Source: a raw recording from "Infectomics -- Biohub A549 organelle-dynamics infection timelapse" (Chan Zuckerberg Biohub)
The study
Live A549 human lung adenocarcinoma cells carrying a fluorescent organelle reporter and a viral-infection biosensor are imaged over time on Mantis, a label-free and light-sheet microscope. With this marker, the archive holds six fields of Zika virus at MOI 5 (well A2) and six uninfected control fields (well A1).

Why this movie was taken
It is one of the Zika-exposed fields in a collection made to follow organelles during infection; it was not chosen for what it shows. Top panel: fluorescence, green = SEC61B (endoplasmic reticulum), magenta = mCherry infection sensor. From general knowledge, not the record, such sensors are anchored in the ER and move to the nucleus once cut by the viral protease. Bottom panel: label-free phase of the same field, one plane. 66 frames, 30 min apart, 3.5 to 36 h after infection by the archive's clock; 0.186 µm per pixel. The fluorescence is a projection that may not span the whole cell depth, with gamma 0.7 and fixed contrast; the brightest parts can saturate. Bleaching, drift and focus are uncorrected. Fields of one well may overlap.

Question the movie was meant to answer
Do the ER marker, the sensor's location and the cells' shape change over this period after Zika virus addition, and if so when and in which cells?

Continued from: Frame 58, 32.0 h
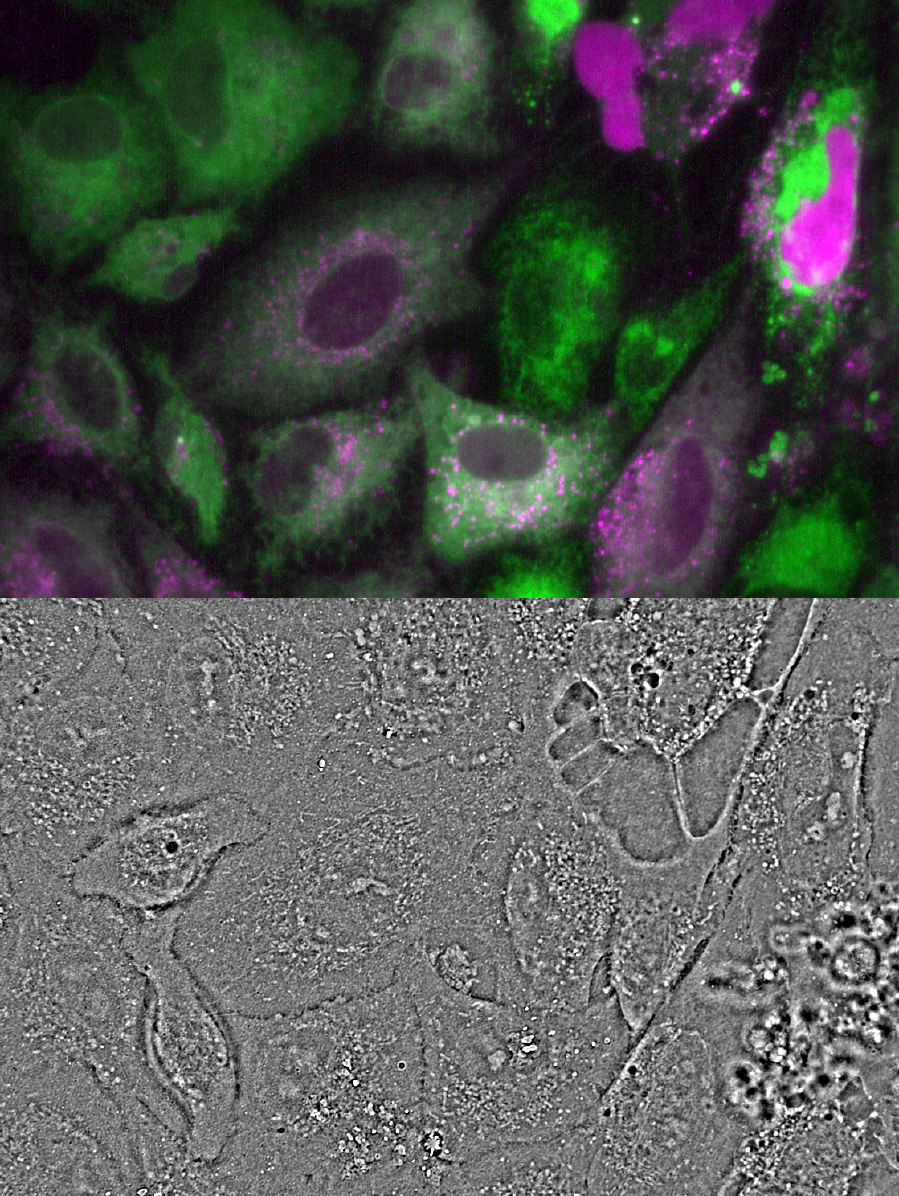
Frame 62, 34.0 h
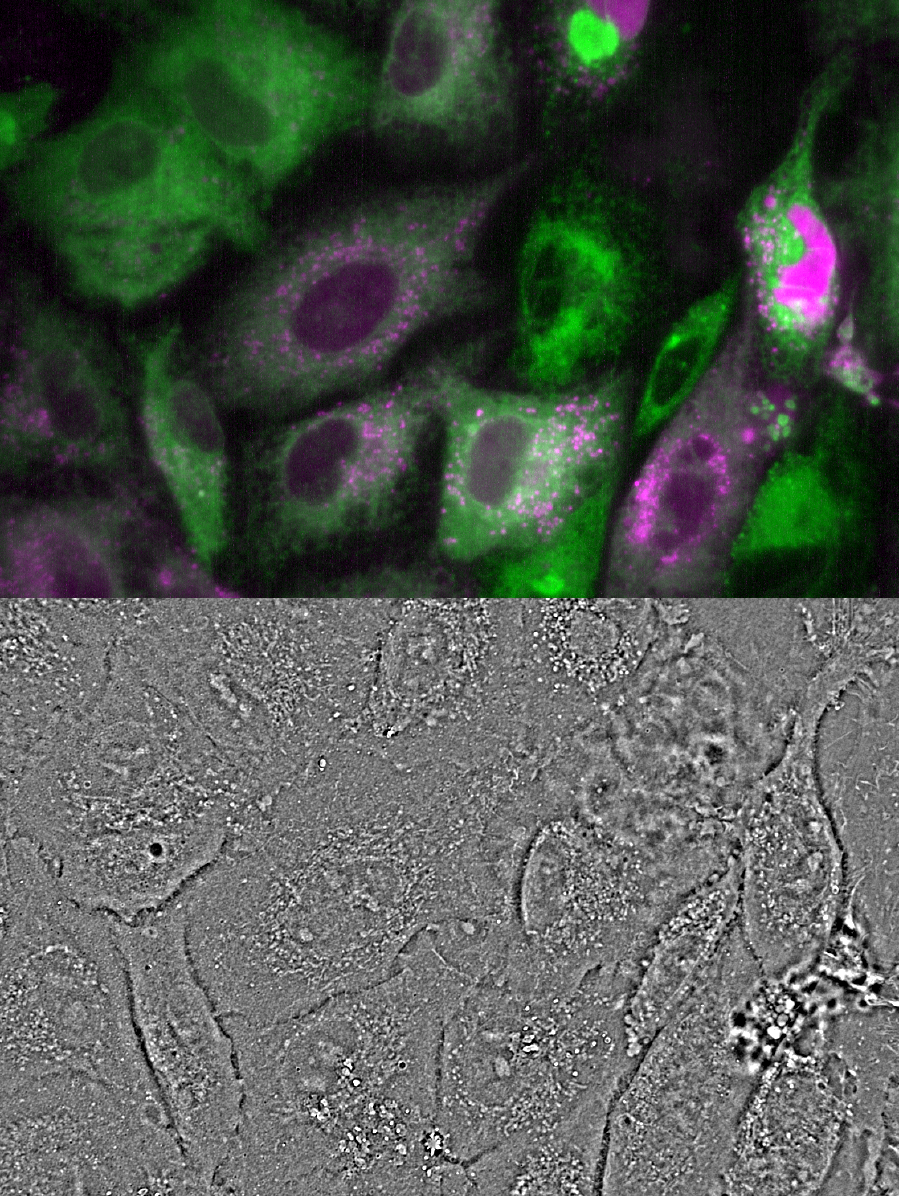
The central A549 cell fails catastrophically about 20 h after its nuclei began gaining mCherry. At 33.5 h bright nuclei, mCherry-filled vesicles and taut membrane spans remain; by 34.0 h only a faint fluorescent haze and a disordered, defocused phase mass lie there. Membrane rupture would spill freed mCherry, though detachment could also lift the remnants out of the imaged layer. Three sensor-positive cells have now been lost, consistent with late viral killing, but reporter toxicity is not excluded.

The upper-right cell survives. It extends an ER fan downward past the debris of its dead neighbours, pulls it in by 34.0 h and narrows above into an ER-filled tail, while its mCherry-rich nucleus stays folded around the SEC61B mass. Losing tension from the dead cells could contribute.

At the top edge, a compact ER body in view since 32.0 h proves to sit beside an mCherry-rich nucleus, another cell pairing the two features. The wedge cell's daughters flatten with mCherry-poor nuclei. Near the debris, the elongated, puncta-rich neighbour's nucleus becomes irregular by 34.0 h while vesicles mass around it, without sensor gain; this may be the start of mitosis.

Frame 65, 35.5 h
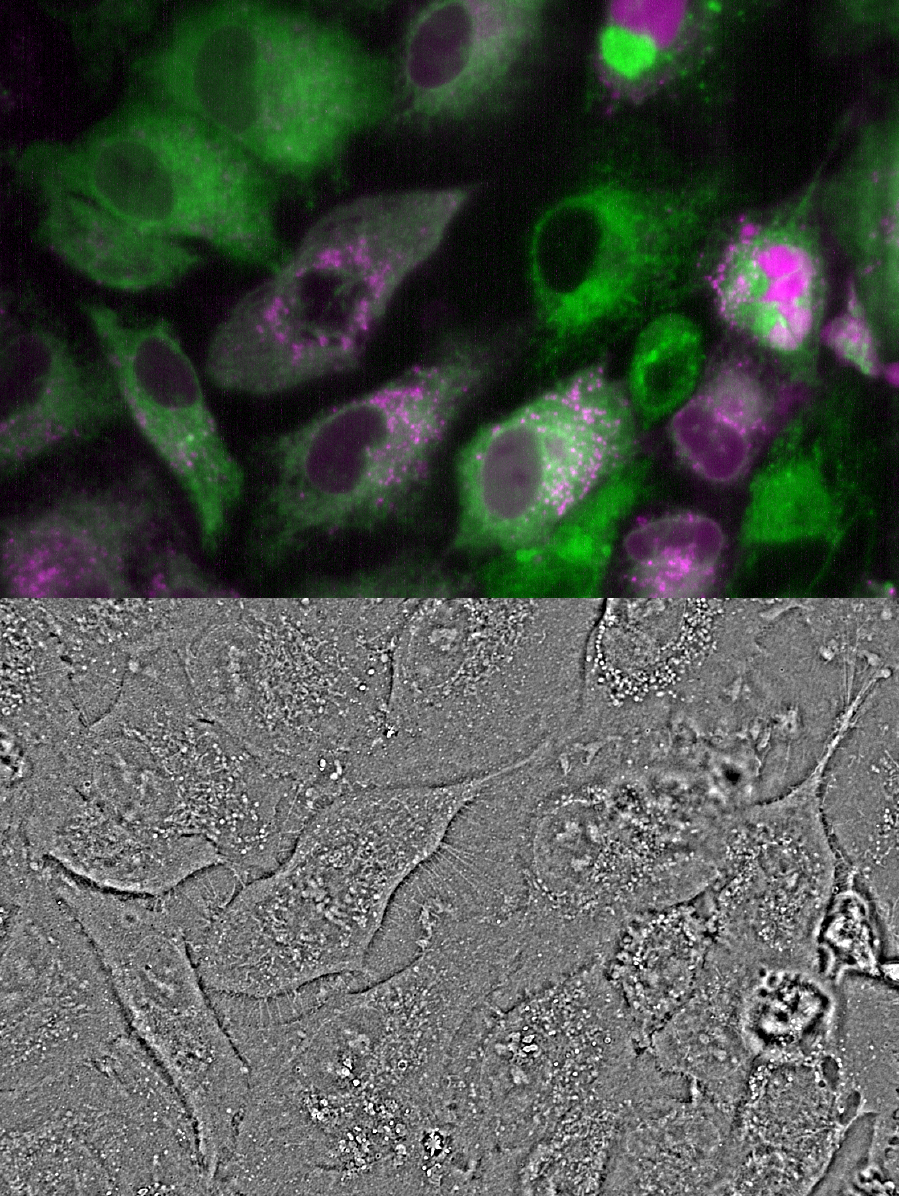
Two A549 cells without strong sensor release enter mitosis, so cycling continues late in the exposed well. The elongated, puncta-rich neighbour beside the debris contracts by 34.5 h around a jagged zone free of ER and vesicles, as expected once the nuclear envelope breaks down around condensed chromosomes. Two daughters are present at 35.0 h, with ER-rimmed nuclei by 35.5 h. This confirms that the irregular nucleus at 34.0 h was mitotic onset. Modest mCherry in the daughter nuclei could be trapped during envelope reassembly, so it is weak evidence of cleavage.

The broad, oval-nucleus cell beside the upper-left group follows abruptly: smooth-nucleated through 35.0 h, by 35.5 h it retracts onto fibres with vesicles around a dark, ragged centre, probably prometaphase.

The upper-right sensor-positive cell rounds up, its tail thins, and clefts divide its mCherry-rich nucleus into lobes among ER masses. This may be pre-lethal contraction, but it is still alive. The top-edge cell keeps its ER body and nuclear sensor. Scattered mCherry puncta at the central cell's site disappear by 35.5 h, supporting its loss.

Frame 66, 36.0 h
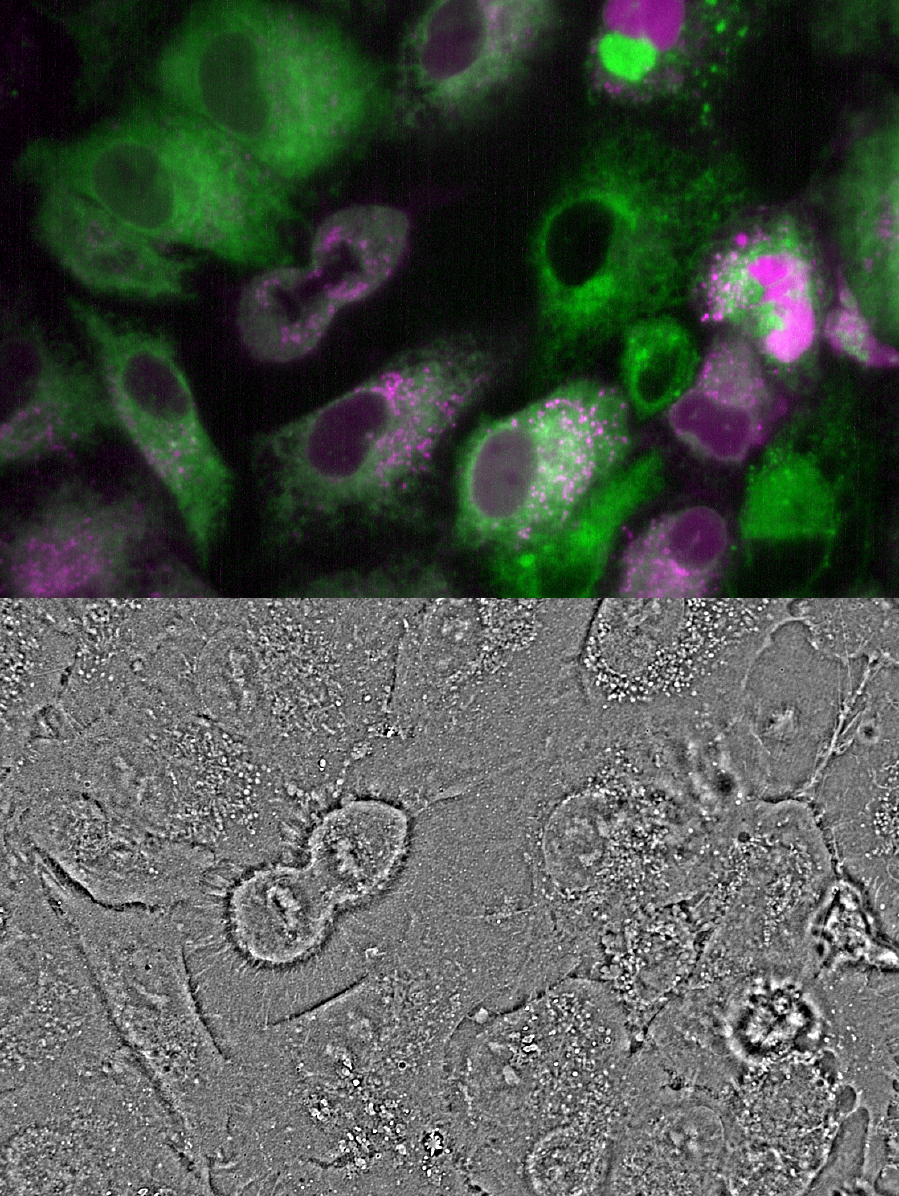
The broad, oval-nucleus A549 cell, which never showed strong sensor release, completes chromosome separation and is now in cytokinesis, confirming the mitotic entry read at 35.5 h. Within 30 min its ragged centre resolves into two chromosome masses, one per daughter, on either side of a deep furrow, presumably closed by an actomyosin ring. Its mCherry vesicles are shared between both halves, and retraction fibres fringe the rounded edges.

The elongated neighbour's daughters still hold only modest nuclear mCherry, and the lower nucleus rounds up, so post-mitotic trapping remains the simpler explanation.

The upper-right cell survives to the end with lobed, mCherry-rich nuclear profiles among ER masses, and its upper tail has largely withdrawn. The top-edge cell keeps its ER body and nuclear sensor.

Overall, strong sensor release arises in a minority of this field's cells from about 12.5–14 h, often with condensed ER, and some of these cells die from 31 h; others keep dividing. Two uninfected control fields show weak nuclear mCherry but no nuclei that rise to these levels, so Zika is the likeliest cause, though no viral stain confirms it.

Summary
Zika translates its polyprotein on the ER and cleaves it with NS2B-NS3 protease; the sensor should report that protease by moving mCherry from ER to nucleus. From 3.5 to 9.5 h the A549 cells crawl and reshape, with extended ER and only weak nuclear mCherry. The large binucleate central cell gains nuclear mCherry from 12.5–14 h, roughly triples its 9.5 h level by 17 h and then slows. Smaller right-hand cells show compact ER masses from 12.5–16 h, with nuclear sensor rising over many hours; in one, the mass rounds into a smooth body by 19.5 h. The later column-shaped cell is a daughter from a division at 10–10.5 h.

Outcomes then diverge. The cell with the smooth ER body and the column-shaped cell bleb and fragment at 31–32 h. The central cell retracts from about 28 h and is lost between 33.5 and 34 h, by rupture or detachment. The upper-right cell, as rich in nuclear sensor, rounds up but persists to 36 h. Meanwhile cells without strong release keep ordinary ER and divide, at about 16, 19, 27, 30.5, 35 and 36 h, and probably one at 20 h. Virus very probably drives the sensor-positive path.

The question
Largely answered. All three readouts change, but only in some cells. Sensor location changes most clearly: weak nuclear signal at 9.5 h becomes intense by 22.5 h in the central and right-hand cells. Two uninfected control fields show weak nuclear mCherry but no comparable rise, while another field of the exposed well has about a dozen bright nuclei by 21 h. A similar reporter in dengue-infected cells starts moving at about 8 h and reaches half its maximum at about 14 h [PMC9640912], so the timing fits protease. ER condensation accompanies release in the right-hand, upper-right and top-edge cells (22.5, 30, 36 h), but not in the central cell, whose ER stays thin and spread. Shape changes are least specific, because migration and mitosis also cause them; late retraction, blebbing and loss in sensor-positive cells (28–34 h) are the best candidates for viral damage. Many cells never show strong release. A viral stain would settle which cells are infected; cells crossing the field edge also blur onset times.

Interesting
1. Compact SEC61B bodies, one about 10 µm across, hollow or notch sensor-positive nuclei (22.5, 30 h), yet a sensor-poor cell formed an ER bar that largely dispersed by 32 h. In other work, Zika gathers ER clusters that grow, merge and converge beside the nucleus into replication compartments of 50–300 µm² [PMC10754076], much as the globules here consolidate. The reversible bar could be reporter-driven stacking. Moderately sure they are distinct; unsure of identity. Test: correlative electron microscopy with dsRNA and NS3 staining, and untagged cells.

2. No cell with strong sensor release was seen to divide, though at least seven divisions occurred. Recent division does not protect: one daughter born at 10.5 h slowly filled its nucleus with mCherry and died by 32 h. Infection could block the cycle once protease builds up, or cycling cells could simply be less often infected. Few cells are sampled. Test: lineage tracking with a cell-cycle reporter in both wells.

3. The central cell's mCherry vesicle field looks sparser at 22.5 and 30 h than at 9.5 h, while its nuclei are far brighter. Cleavage may divert mCherry from lysosomal delivery, perhaps from ER-phagy. Low confidence: the cell is partly out of view and reshaping, and bleaching is uncorrected. Test: LAMP1 co-imaging, an ER-phagy block, and an uncleavable sensor.

